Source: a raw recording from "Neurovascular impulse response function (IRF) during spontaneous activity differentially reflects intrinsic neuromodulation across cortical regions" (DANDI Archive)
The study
The authors use widefield imaging of dorsal cortex in awake, head-fixed mice to ask whether the coupling between spontaneous neuronal activity and haemodynamics depends on neuromodulation by norepinephrine or acetylcholine, while pupil, whisking and body movement track arousal.

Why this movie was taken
It is one of many resting-state recordings, not chosen for its content. Female Thy1-jRGECO1a mouse with a GRAB-ACh sensor, windows over both hemispheres, anterior up (may be rotated or mirrored); no stimulus. Left: population neuronal calcium (jRGECO1a). Middle: acetylcholine (GRAB-ACh). Right: total haemoglobin, from reflectance. The panels show the same field as change from each pixel's clip median, brighter is more; outside the exposed cortex is black. The excerpt covers 0-54 s in 181 frames, 0.3 s apart; every second frame of the middle and right panels is interpolated. Ranges, black to white: calcium -6.4 to +8.0% dF/F, GRAB -3.5 to +4.4% dF/F, haemoglobin -2.3 to +2.7 uM. Maps are smoothed and fluorescence is corrected for haemoglobin absorption, but vessel artefacts can remain; motion and bleaching were not corrected for the clip. Single cells are not resolved; no scale bar. Pupil means were 36-42% of eye diameter (recording median 43); body movement varied, highest at about 20-26 s.

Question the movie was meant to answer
How do spontaneous calcium, acetylcholine and blood volume vary across cortex and time, and how are they related?

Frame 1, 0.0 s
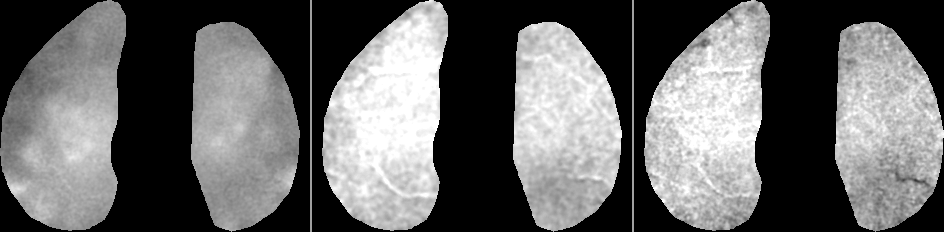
The dorsal cortex of this awake mouse combines three interacting systems. Excitatory pyramidal neurons carry jRGECO1a, so its signal reports their pooled spiking and the calcium entry in their dendrites and axons. Cholinergic axons, mostly from the basal forebrain, release acetylcholine, which GRAB-ACh senses outside the cells. Arterioles dilate when neurons and interneurons release vasoactive signals, and in other work total haemoglobin, a proxy for blood volume, follows activity by about a second or more. Acetylcholine, rising with arousal, can alter both neuronal firing and vessel tone. The recording asks how tightly these stay linked without a stimulus.

At the start, acetylcholine is well above its clip median across most of the larger exposed hemisphere and more modestly in the other, where posterior cortex is lower. Blood volume is also raised, most strongly in that same hemisphere. Neuronal calcium is only moderate and patchier, higher in central and posterior-lateral cortex and lower anterolaterally. The vessels are therefore probably still responding to activity or arousal before the clip. The GRAB-ACh level needs caution: vessel outlines show incomplete haemoglobin correction, and uncorrected bleaching would favour early brightness. One frame cannot establish cause.

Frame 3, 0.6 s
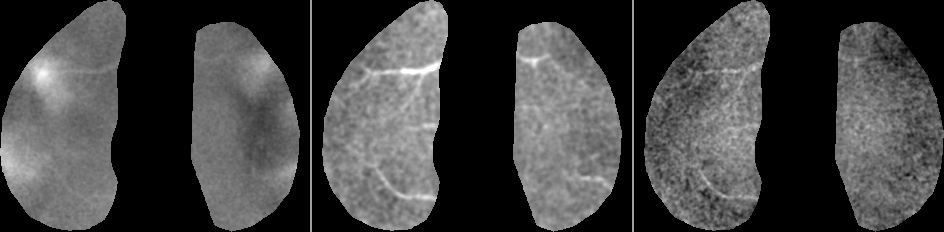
Neuronal activity reorganises within 0.6 s: pyramidal populations in central cortex quieten while lateral populations activate in both hemispheres. At 0.3 s jRGECO1a rises along the lateral margins. By 0.6 s it has concentrated in an anterolateral focus, brightest in the larger exposed hemisphere, and in posterior-lateral cortex, while the other hemisphere's mid-lateral cortex drops below its median. Roughly mirrored foci suggest networks coupled through the corpus callosum or shared thalamic drive; the dip probably reflects reduced firing after the brief activation.

GRAB-ACh falls to near its median across both hemispheres, and total haemoglobin falls too, by nearly 2 uM on average, going lowest laterally and anterolaterally. So broad and simultaneous a drop is too fast for ordinary vessel constriction, and the active anterolateral cortex shows no blood-volume rise yet. The excerpt starts in the middle of a longer recording, so illumination settling at start-up is not the reason; slight movement or coarsely sampled breathing and pulsation are likelier, and the earlier idea of vessels still responding is now doubtful. Real acetylcholine clearance may contribute but cannot be separated here.

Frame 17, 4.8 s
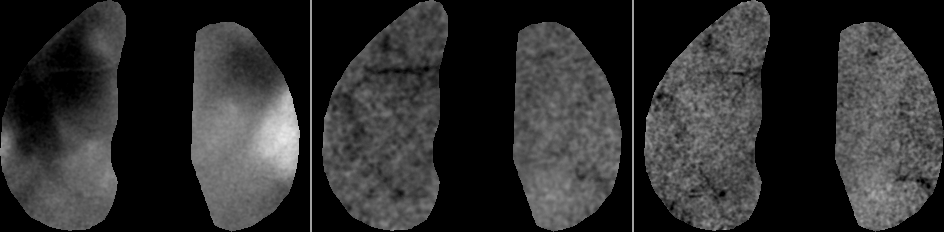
Lateral pyramidal populations fire in separate bursts, each followed by suppression, and the hemispheres fall out of step. In the larger exposed hemisphere, lateral jRGECO1a is strong at 0.9-1.2 s, drops below its median by 2.1 s, rises together with the opposite margin at 3.9 s, then peaks almost alone at 4.2 s. Within 0.6 s most of that hemisphere's anterior and lateral cortex goes deeply quiet, while a small lateral focus in the other hemisphere expands and brightens. Synchronous firing followed by recurrent inhibition, potassium-mediated hyperpolarisation or lost thalamic drive could produce this. Callosal conduction takes only tens of milliseconds, so the offset suggests slower network recruitment, not simple relay.

GRAB-ACh and haemoglobin fluctuate broadly and show no clear matching foci. Both dip at about 1.2-1.8 s and recover by 3.0 s. Against that shared swing, lateral blood volume in the larger hemisphere recovers slightly ahead of the rest, by about 0.3 uM at 1.8-2.4 s, roughly 1 s after its first burst; this is too small to establish coupling. Vessels in the two signals switch between bright and dark together, suggesting movement or undersampled pulsation.

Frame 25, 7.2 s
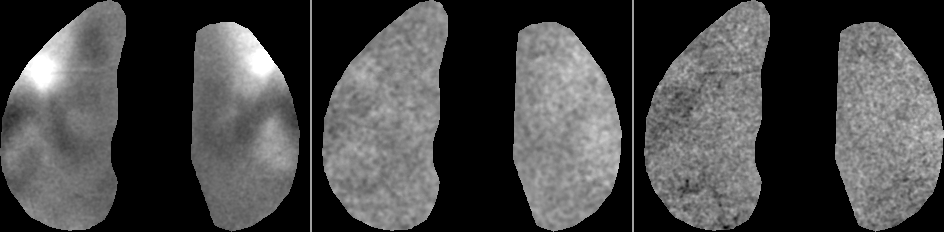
Pyramidal networks in the two hemispheres come back into step, and the active zone moves from lateral to anterolateral cortex. At 5.1 s, neurons along the lateral margin of the deeply quiet hemisphere fire strongly, joining the opposite lateral focus about 0.3-0.6 s late, so the mismatch was brief. By 5.7-6.0 s anterolateral cortex is quiet on both sides; mirrored anterolateral foci then appear at 6.3 s and saturate the range by 6.9 s, while mid-lateral cortex dips and partly recovers by 7.2 s. This near-simultaneity suits callosal coupling or shared thalamic drive; the location suggests orofacial sensorimotor cortex, though no behaviour is visible.

GRAB-ACh rises broadly between 6.0 and 7.2 s without tight foci, opposite to bleaching. It may be diffuse release with arousal, but is still within the range of earlier swings. Haemoglobin brightens laterally in both hemispheres at 6.0 s, about 1 s after the lateral bursts, a plausible vascular response, but one side has lost it by 7.2 s, so the link remains tentative.

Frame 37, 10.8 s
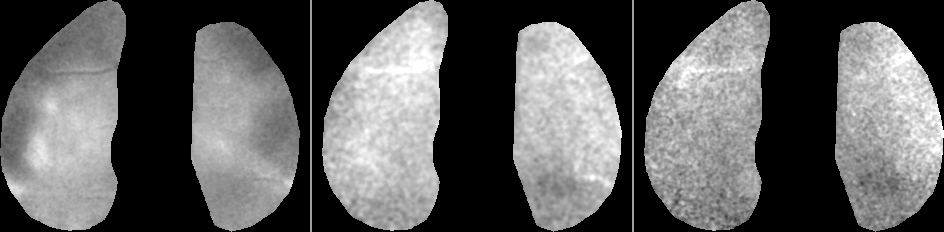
Anterolateral pyramidal populations fire a train of bursts, and blood volume rises over the same cortex on both sides, which strengthens the link I called tentative. After the long burst near 7 s they pause at 7.8 s, as mirrored central foci briefly activate, then fire together again at 8.1, 8.7 and 9.6 s with silences between; frames 0.3 s apart may hide a faster rhythm. Total haemoglobin is already raised anterolaterally by 7.8 s, about 1.5 s after the train began at 6.3 s, reaches about 2.4 uM by 8.4 s and is still about 2 uM at 10.8 s. Arteriole dilation driven by active neurons and interneurons, and renewed by each burst, would produce such a plateau. Lateral populations fire strongly on both sides at 9.0-9.6 s and drop below their median by 9.9 s. Haemoglobin then rises laterally in the smaller hemisphere by 10.2-10.8 s, but little in the other.

GRAB-ACh brightens beside the anterolateral haemoglobin foci and along a vessel, so that local signal is probably imperfect haemoglobin correction. Its jump between 10.2 and 10.8 s differs: it rises from about 1% to 2.6% across most of the cortex while mean haemoglobin stays level, and calcium rises broadly with it. Diffuse cholinergic release accompanying raised network activity is plausible, though one rise cannot establish it.

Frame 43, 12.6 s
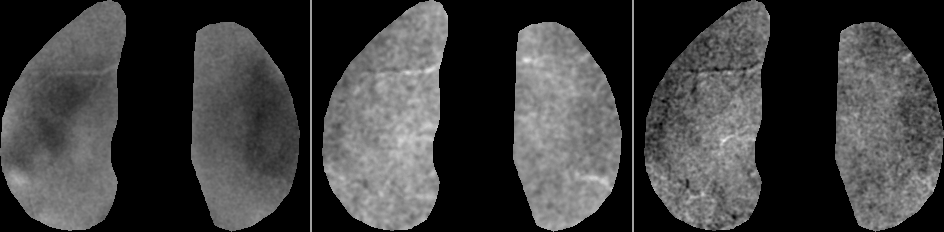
Pyramidal firing becomes almost cortex-wide and then gives way to bilateral suppression. From 10.8 s jRGECO1a rises over most of the exposed cortex, including posterior areas, and at 11.1 s about three-quarters of it is clearly active; two elongated central-lateral foci stand out in the larger hemisphere beside a quiet lateral margin. Calcium stays moderately raised until 12.0 s, when that margin and its opposite counterpart fire together, and by 12.6 s mid-lateral cortex is quiet on both sides, leaving a small posterior-lateral focus. Such breadth suggests shared thalamic or neuromodulatory drive; recurrent inhibition or loss of that drive could end it.

GRAB-ACh stays broadly high, at about 2-3%, through the same 10.8-12.0 s and falls as calcium falls. That makes brief cholinergic release tied to overall network activity more plausible, but haemoglobin peaks at 11.4 s and falls almost in parallel, so residual absorption could contribute. Anterolateral blood volume holds its plateau until 11.4 s and is dropping by 12.0 s, about 2 s after the last strong anterolateral burst. The lateral rise in the smaller hemisphere also fades after about 11.7 s, fitting a delayed response to the 9.0-9.6 s firing. Central haemoglobin remains relatively higher than lateral at 12.6 s, possibly following the central activity; the 12.0 s burst is too recent to judge.

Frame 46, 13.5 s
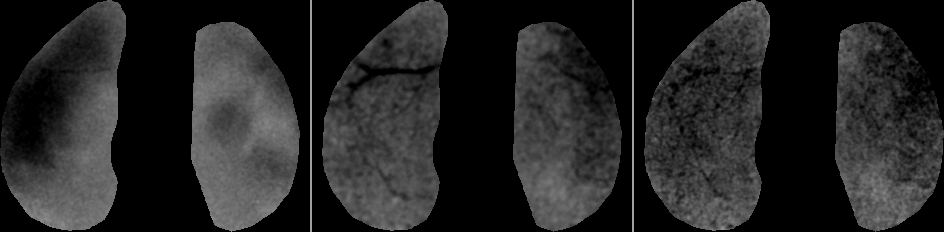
Lateral pyramidal networks fire again, briefly and in sequence, before the two hemispheres split. At 12.9 s jRGECO1a rises in the smaller hemisphere's lateral cortex while anterior cortex is quiet on both sides. By 13.2 s both lateral margins fire, saturating the range in the larger hemisphere, where an anterior focus joins. By 13.5 s that hemisphere's anterior and lateral cortex is deeply suppressed, while the other stays nearer its median except for central and anterolateral dips. A one-sided pause suggests local recurrent inhibition or a unilateral loss of thalamic drive. The lateral signal falls by about 11% dF/F within 0.3 s. Half-decay times of 110-180 ms in other Thy1-jRGECO1a mice (PMC6181368) permit a plunge this quick if firing nearly stops, though movement may add to it.

GRAB-ACh keeps falling broadly, consistent with the end of brief cholinergic release. Haemoglobin falls too, a pairing that would fit overcorrection of absorption rather than undercorrection. Blood volume is low laterally 1.2-1.5 s after the 12.0 s burst, but it has dropped by about 2 uM over the whole cortex, so a local response to that firing cannot be judged against the shared fall.

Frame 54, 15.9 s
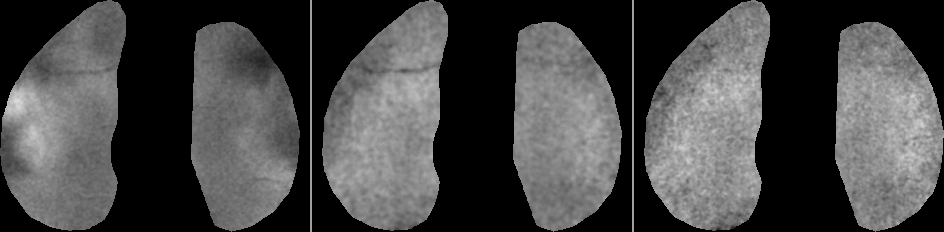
Pyramidal networks go through a full burst-pause-restart cycle, with both hemispheres starting it together. Mirrored central foci fire at 13.8 s, ending the one-sided pause. By 14.4 s almost all exposed cortex is deeply quiet except the posterior ends, the widest suppression so far. This suggests shared withdrawal of thalamic or neuromodulatory drive as well as local inhibition. Central and lateral foci return at 14.7-15.0 s, but activity then becomes asymmetric: by 15.9 s two lateral foci fire in the larger hemisphere while anterolateral and lateral cortex opposite is quiet.

GRAB-ACh bottoms out with calcium at 14.4 s, then rises broadly above its median by 15.9 s. Haemoglobin turns upward earlier, so simple overcorrection cannot explain both signals. Low acetylcholine may favour the pause, but the order does not show cause. By 15.6-15.9 s blood volume is high centrally but still low along the larger hemisphere's anterolateral margin, which was silent at 13.8 s. This pattern, about 2 s after the burst, again supports neurovascular coupling, although the initial broad rise probably has another source.

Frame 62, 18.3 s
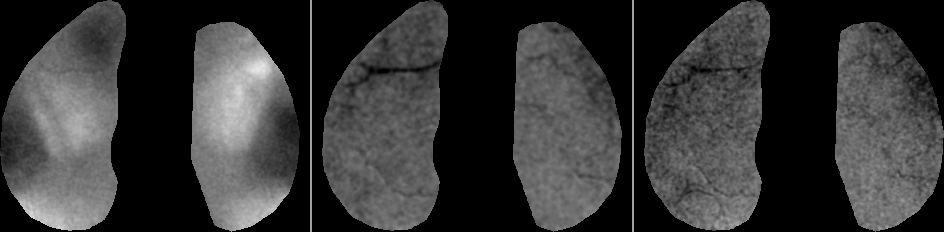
Central and lateral pyramidal populations alternate in both hemispheres over about 2 s. At 16.2 s jRGECO1a rises centrally as the lateral margins fall; at 16.8-17.1 s lateral and anterolateral foci fire while central cortex is near its median. By 17.4 s the smaller hemisphere's lateral cortex is suppressed. Strong central activation with deep lateral silence returns on both sides at 18.3 s. The mirrored pattern suggests alternating thalamocortical or callosally coupled networks, with local inhibition perhaps helping end each burst.

GRAB-ACh stays broadly high from 16.2 to 16.8 s, then drops below its median by 18.0 s, and remains low as central neurons reactivate, so this burst needs no matching cholinergic rise. Haemoglobin falls with it, remaining lowest anterolaterally more than 1 s after the anterolateral firing; no local vascular rise follows, so a single brief burst does not always gain one. Vessels flip from bright to dark in both signals, so movement or residual absorption probably contributes to the shared fall, alongside possible acetylcholine clearance.

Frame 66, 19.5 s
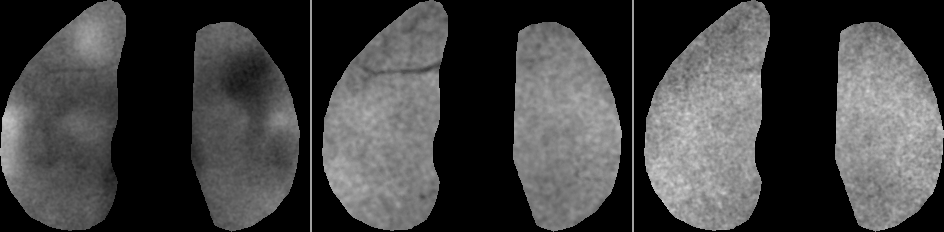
Pyramidal populations end the central burst quickly and enter an uneven pause. Central jRGECO1a has faded by 18.6 s, most completely in the smaller hemisphere, where a brief lateral focus replaces it. By 19.2 s most cortex is near its median. At 19.5 s central cortex is quiet on both sides and the smaller hemisphere's anterolateral cortex is deeply suppressed, while the larger hemisphere's anterior cortex and lateral margin fire. Local inhibition after the burst probably contributes, with unequal thalamic or callosal drive adding the asymmetry.

GRAB-ACh is lowest at 18.6 s and above its median by 19.5 s, just as calcium falls. This weakens my suggestion at 14.4 s that low acetylcholine favours pauses. Haemoglobin climbs with it, mostly between 18.6 and 19.2 s, about 1 s after the central burst but also over lateral cortex that was silent then. So broad and fast a rise suggests a shared arousal or systemic influence, or residual artefact, more than local coupling; interpolation hides which signal leads.

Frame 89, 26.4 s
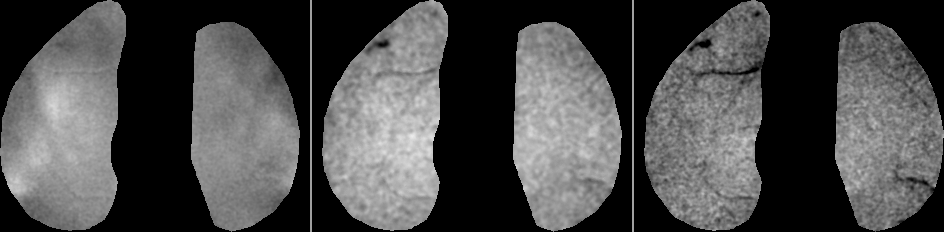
Pyramidal populations swing between lateral and central cortex in strong bilateral cycles, and blood volume follows the second one clearly. Both lateral margins fire at 19.8-20.1 s as central cortex falls silent, and calcium rises over most of the cortex at 20.4 s. From 21.3 to 21.9 s mirrored lateral foci fire, with an anterior focus in the larger hemisphere, around a deeply quiet centre. By 22.8 s the larger hemisphere's margin has gone silent, but its counterpart still fires; by 24.0 s both are suppressed. Total haemoglobin is already higher laterally than centrally at 22.2 s, and at 22.8 s is high laterally and anteriorly and low centrally, repeating the calcium map within about 1 s, as expected of arteriole dilation. By 24.0 s the lateral excess has gone and the anterior one remains. A separate dip at 20.4 s, nearly 2 uM across the whole cortex and mostly reversed 0.6 s later, is too brief for vessel tone and falls at the start of the movement period, so it is probably movement-related.

GRAB-ACh is also low centrally at 21.9-22.8 s, so local release or residual correction could contribute. It climbs as calcium rises broadly from 25.5 s and peaks near 2% at 25.8 s. Haemoglobin is raised then too, but falls to its median by 26.4 s while GRAB-ACh stays up, so absorption alone does not explain it. Cholinergic release late in the movement of about 20-26 s is plausible, although acetylcholine dipped while movement was strongest.

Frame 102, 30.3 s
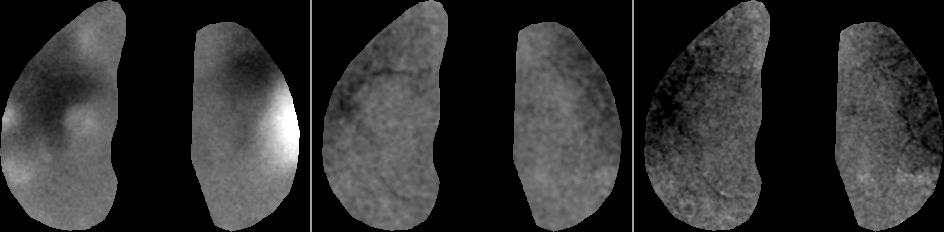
Pyramidal networks pass activity between anterolateral, central and lateral cortex, ending with one hemisphere dominating. At 27.3 s the smaller hemisphere falls largely quiet while the other keeps a posterior-lateral focus, and 0.3 s later the smaller hemisphere's anterolateral and lateral cortex fires. Mirrored anterolateral foci fire at 28.2 s while both lateral margins are quiet, and calcium then rises broadly until 29.1 s. By 30.3 s anterolateral cortex is deeply suppressed on both sides and the smaller hemisphere's lateral population saturates the range. A moderate patch there at 29.4-29.7 s had faded by 30.0 s, so this is a fresh burst. Its counterpart shows only weak foci, so bilateral suppression can accompany a largely one-sided burst. Shared loss of drive plus unequal local recruitment probably explains this.

GRAB-ACh settles after 26.4 s, climbs again to about 1.3% at 29.4 s, around the broad calcium rise, and is below its median by 30.3 s; this again pairs diffuse acetylcholine with overall network activity. Haemoglobin is raised broadly at 28.8-29.4 s, then drops by about 1.7 uM within 0.6 s across the cortex, deepest along anterolateral and lateral cortex, including the lateral area that is about to fire. So fast a shared fall hides any local response to the 28.2 s firing, and fits movement or pulsation better than vasoconstriction.

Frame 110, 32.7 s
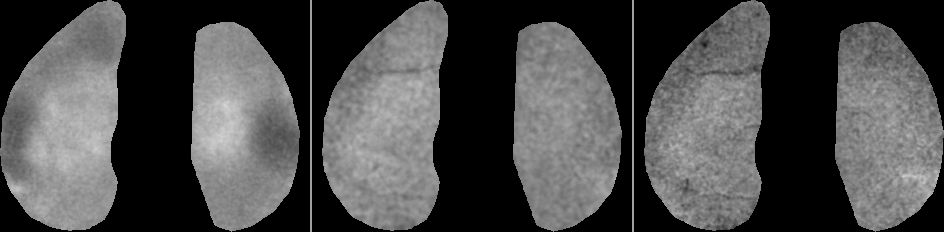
Lateral pyramidal populations carry the one-sided burst into a bilateral one, then fall silent together before central cortex restarts. After the smaller hemisphere's lateral burst, jRGECO1a rises in the opposite central-lateral cortex at 30.6 s, and both lateral margins fire strongly at 31.2 s. By 31.8 s both margins are deeply suppressed while a small anterolateral focus fires in the smaller hemisphere. Calcium then recovers broadly and central foci strengthen by 32.7 s, with lateral cortex still low. That lasting lateral trough suggests local inhibition or hyperpolarisation after the burst, while shared drive revives other regions.

GRAB-ACh is low through 31.8 s and rises broadly by 32.4 s alongside calcium, consistent with renewed cholinergic release. Haemoglobin dips slightly over that step, so a shared haemoglobin rise does not explain it, although vessel contrast still differs between the two signals. Blood volume climbs from its low at 30.0 s to about its median by 31.8 s, fastest laterally. Compared with the rest of the cortex, lateral haemoglobin moves from about 0.9 uM below at 30.0 s to about 0.4 uM above by 31.8-32.4 s on both sides, after the 30.3 and 31.2 s bursts. That lag of about 1 s suits local arteriole dilation beneath a larger shared swing.

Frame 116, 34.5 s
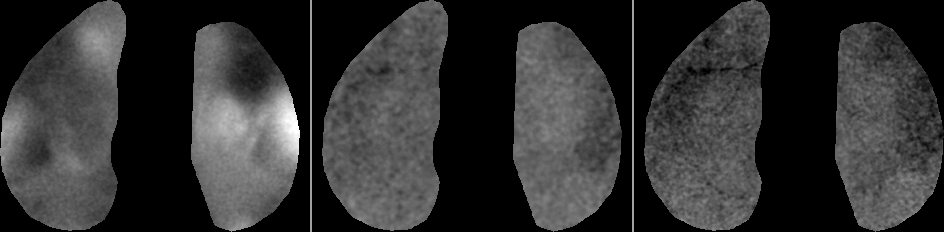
Pyramidal populations hand activity quickly between regions and hemispheres, each burst leaving its own area silent. The larger hemisphere's lateral margin saturates in jRGECO1a at 33.0 s while its counterpart is still quiet; mirrored anterolateral foci fire at 33.3 s, and the smaller hemisphere's lateral cortex follows at 33.6 s as the first margin plunges. By 33.9 s anterolateral cortex is suppressed on both sides. The smaller hemisphere's central cortex then restarts at 34.2 s, sharply bordered by silent lateral cortex that saturates by 34.5 s. That border may mark cortical areas with separate thalamic inputs, and refractory local inhibition probably shapes the order.

GRAB-ACh stays mildly raised until about 33.9 s, then drops broadly, consistent with acetylcholine clearance, so strong firing again continues as it falls. Haemoglobin peaks centrally at 33.0 s, shortly after central activation, as local coupling would predict, but declines afterwards. It remains low laterally about 1-1.5 s after those bursts, so unlike the firing near 31 s they show no local response yet. Opposite vessel contrast at 33.9 s again points to residual absorption.

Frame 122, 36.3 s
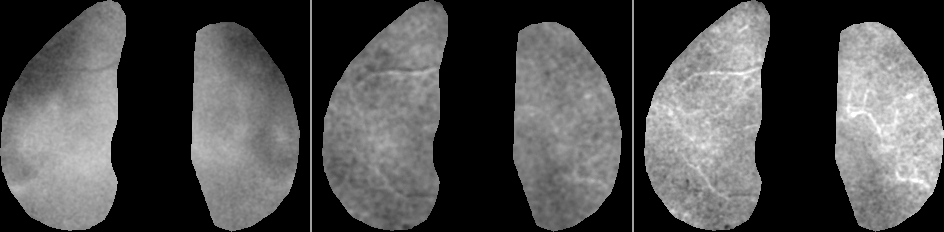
Pyramidal populations shift from one-sided lateral bursts to coordinated bilateral activity, and blood volume rises about a second later. At 34.8 s the smaller hemisphere's lateral burst collapses as the posterior ends of both hemispheres activate. Both lateral margins and central cortex then fire together at 35.1 s. By 35.7 s firing has withdrawn to mirrored central zones, and by 36.3 s jRGECO1a is moderately raised except in suppressed anterolateral cortex. Shared thalamic drive probably recruits both sides, while local inhibition clears the margins.

Total haemoglobin climbs from 35.1-35.4 s and is broadly high by 36.0-36.3 s, with branching surface vessels standing out, most clearly in the smaller hemisphere. The delay suits arteriole dilation after widespread firing, but the rise also covers now-silent anterolateral cortex, so systemic or arousal effects may add.

GRAB-ACh is low during the 35.1 s burst and recovers only by 36.3 s, so cholinergic release did not visibly lead it. One large vessel flips from dark to bright in both signals, so residual absorption or movement may inflate this recovery.

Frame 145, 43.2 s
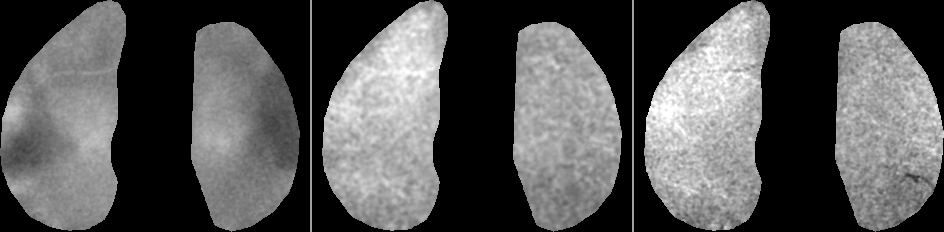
Pyramidal populations fire repeated bilateral anterolateral bursts that leave a clear vascular response, then pass through a broad pause. Anterolateral foci fire on both sides from 36.9 to 37.8 s and again at 39.0, 39.6 and 40.2 s, with lateral foci joining at 37.5 and 40.2 s. As a broad blood-volume peak at 36.6-37.2 s subsides, total haemoglobin becomes high over anterolateral cortex on both sides and low elsewhere by 39.0-39.6 s, about 2 s after the train began. Posterior cortex, active from 38.4 to 39.9 s, gains its own rise by 40.2-40.8 s, strongest in the larger hemisphere. Lateral foci gain little local excess; they fired less persistently, so sustained firing probably dilates arterioles more effectively than isolated bursts.

At 40.8 s the larger hemisphere's lateral margin saturates in jRGECO1a while its counterpart is largely suppressed, and by 41.4 s more than half of the cortex is quiet. Both margins fire strongly at 42.0 s, calcium rises broadly at 42.9 s, and lateral cortex is quiet by 43.2 s. Haemoglobin is then broadly high, most in the larger hemisphere.

GRAB-ACh peaks near 37.2 s with haemoglobin and bright vessels, and later brightens over the anterolateral haemoglobin foci, so residual signal mixing is likely there. It is slightly raised during the 41.4 s pause and rises strongly by 43.2 s after the broad calcium rise, better fitting diffuse cholinergic release, although haemoglobin rises too.

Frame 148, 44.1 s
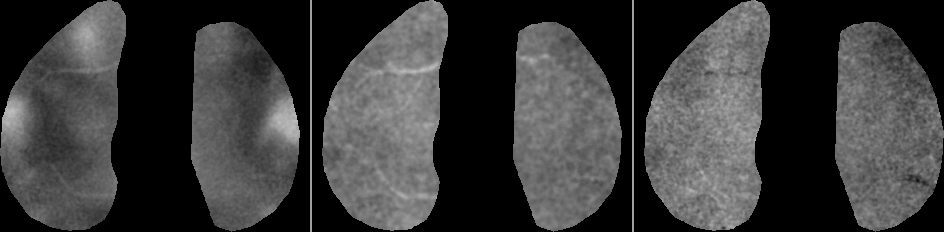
Lateral pyramidal populations fire twice within 0.6 s on both sides, while anterolateral cortex passes through a brief, deep pause. At 43.5 s, jRGECO1a rises sharply at both lateral margins, with weaker foci just anterior and medial to them. By 43.8 s the margins have faded as mirrored anterolateral cortex drops to the bottom of the range. By 44.1 s the margins fire again, the pause has partly lifted, and an anterior focus appears in the larger hemisphere. The deeply silenced zone showed no burst just beforehand, so shared loss of thalamic drive or inhibition recruited by neighbouring activity fits better than local post-burst inhibition.

GRAB-ACh is still well above its median at 43.8 s but declining, consistent with acetylcholine clearance; vessels stand out brighter, suggesting residual absorption, and its level at 44.1 s is interpolated. Haemoglobin declines in both hemispheres over the same interval, and any response to the new bursts is not yet due.

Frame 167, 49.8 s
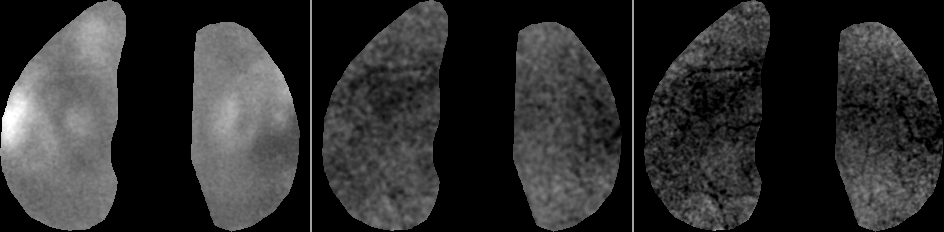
Pyramidal networks produce two anterolateral bursts, the second with a clear blood-volume response, then return to one-sided firing. Anterolateral foci fire on both sides at 44.4 s as lateral cortex goes quiet, and mild central-lateral activation follows at 45.0 s. At 46.8 s jRGECO1a saturates in anterolateral foci on both sides, with lateral foci behind them, while central cortex is deeply quiet. At 47.1 s the anterolateral foci still fire but nearly all of the larger hemisphere's central and lateral cortex is silenced, with a milder pause opposite. By 47.4 s total haemoglobin is higher anterolaterally than elsewhere on both sides, and at 48.0 s it peaks there as the rest of the cortex rises too. A lag of about 0.6-1.2 s suits prompt arteriole dilation. Anterolateral neurons are suppressed by 48.9 s, and at 49.8 s the larger hemisphere's lateral margin saturates while its counterpart is partly suppressed.

Haemoglobin then drops widely, least posteriorly, and branching surface vessels are darkest at 49.8 s. That suggests vessel volume falling through recoil or constriction, possibly systemic, although movement could sharpen the vessels.

GRAB-ACh is low during the 46.8 s burst, high at 48.0-48.6 s and low again at 49.8 s. Release therefore did not visibly lead the burst; it may have followed, but the near-parallel haemoglobin swing leaves residual absorption possible.

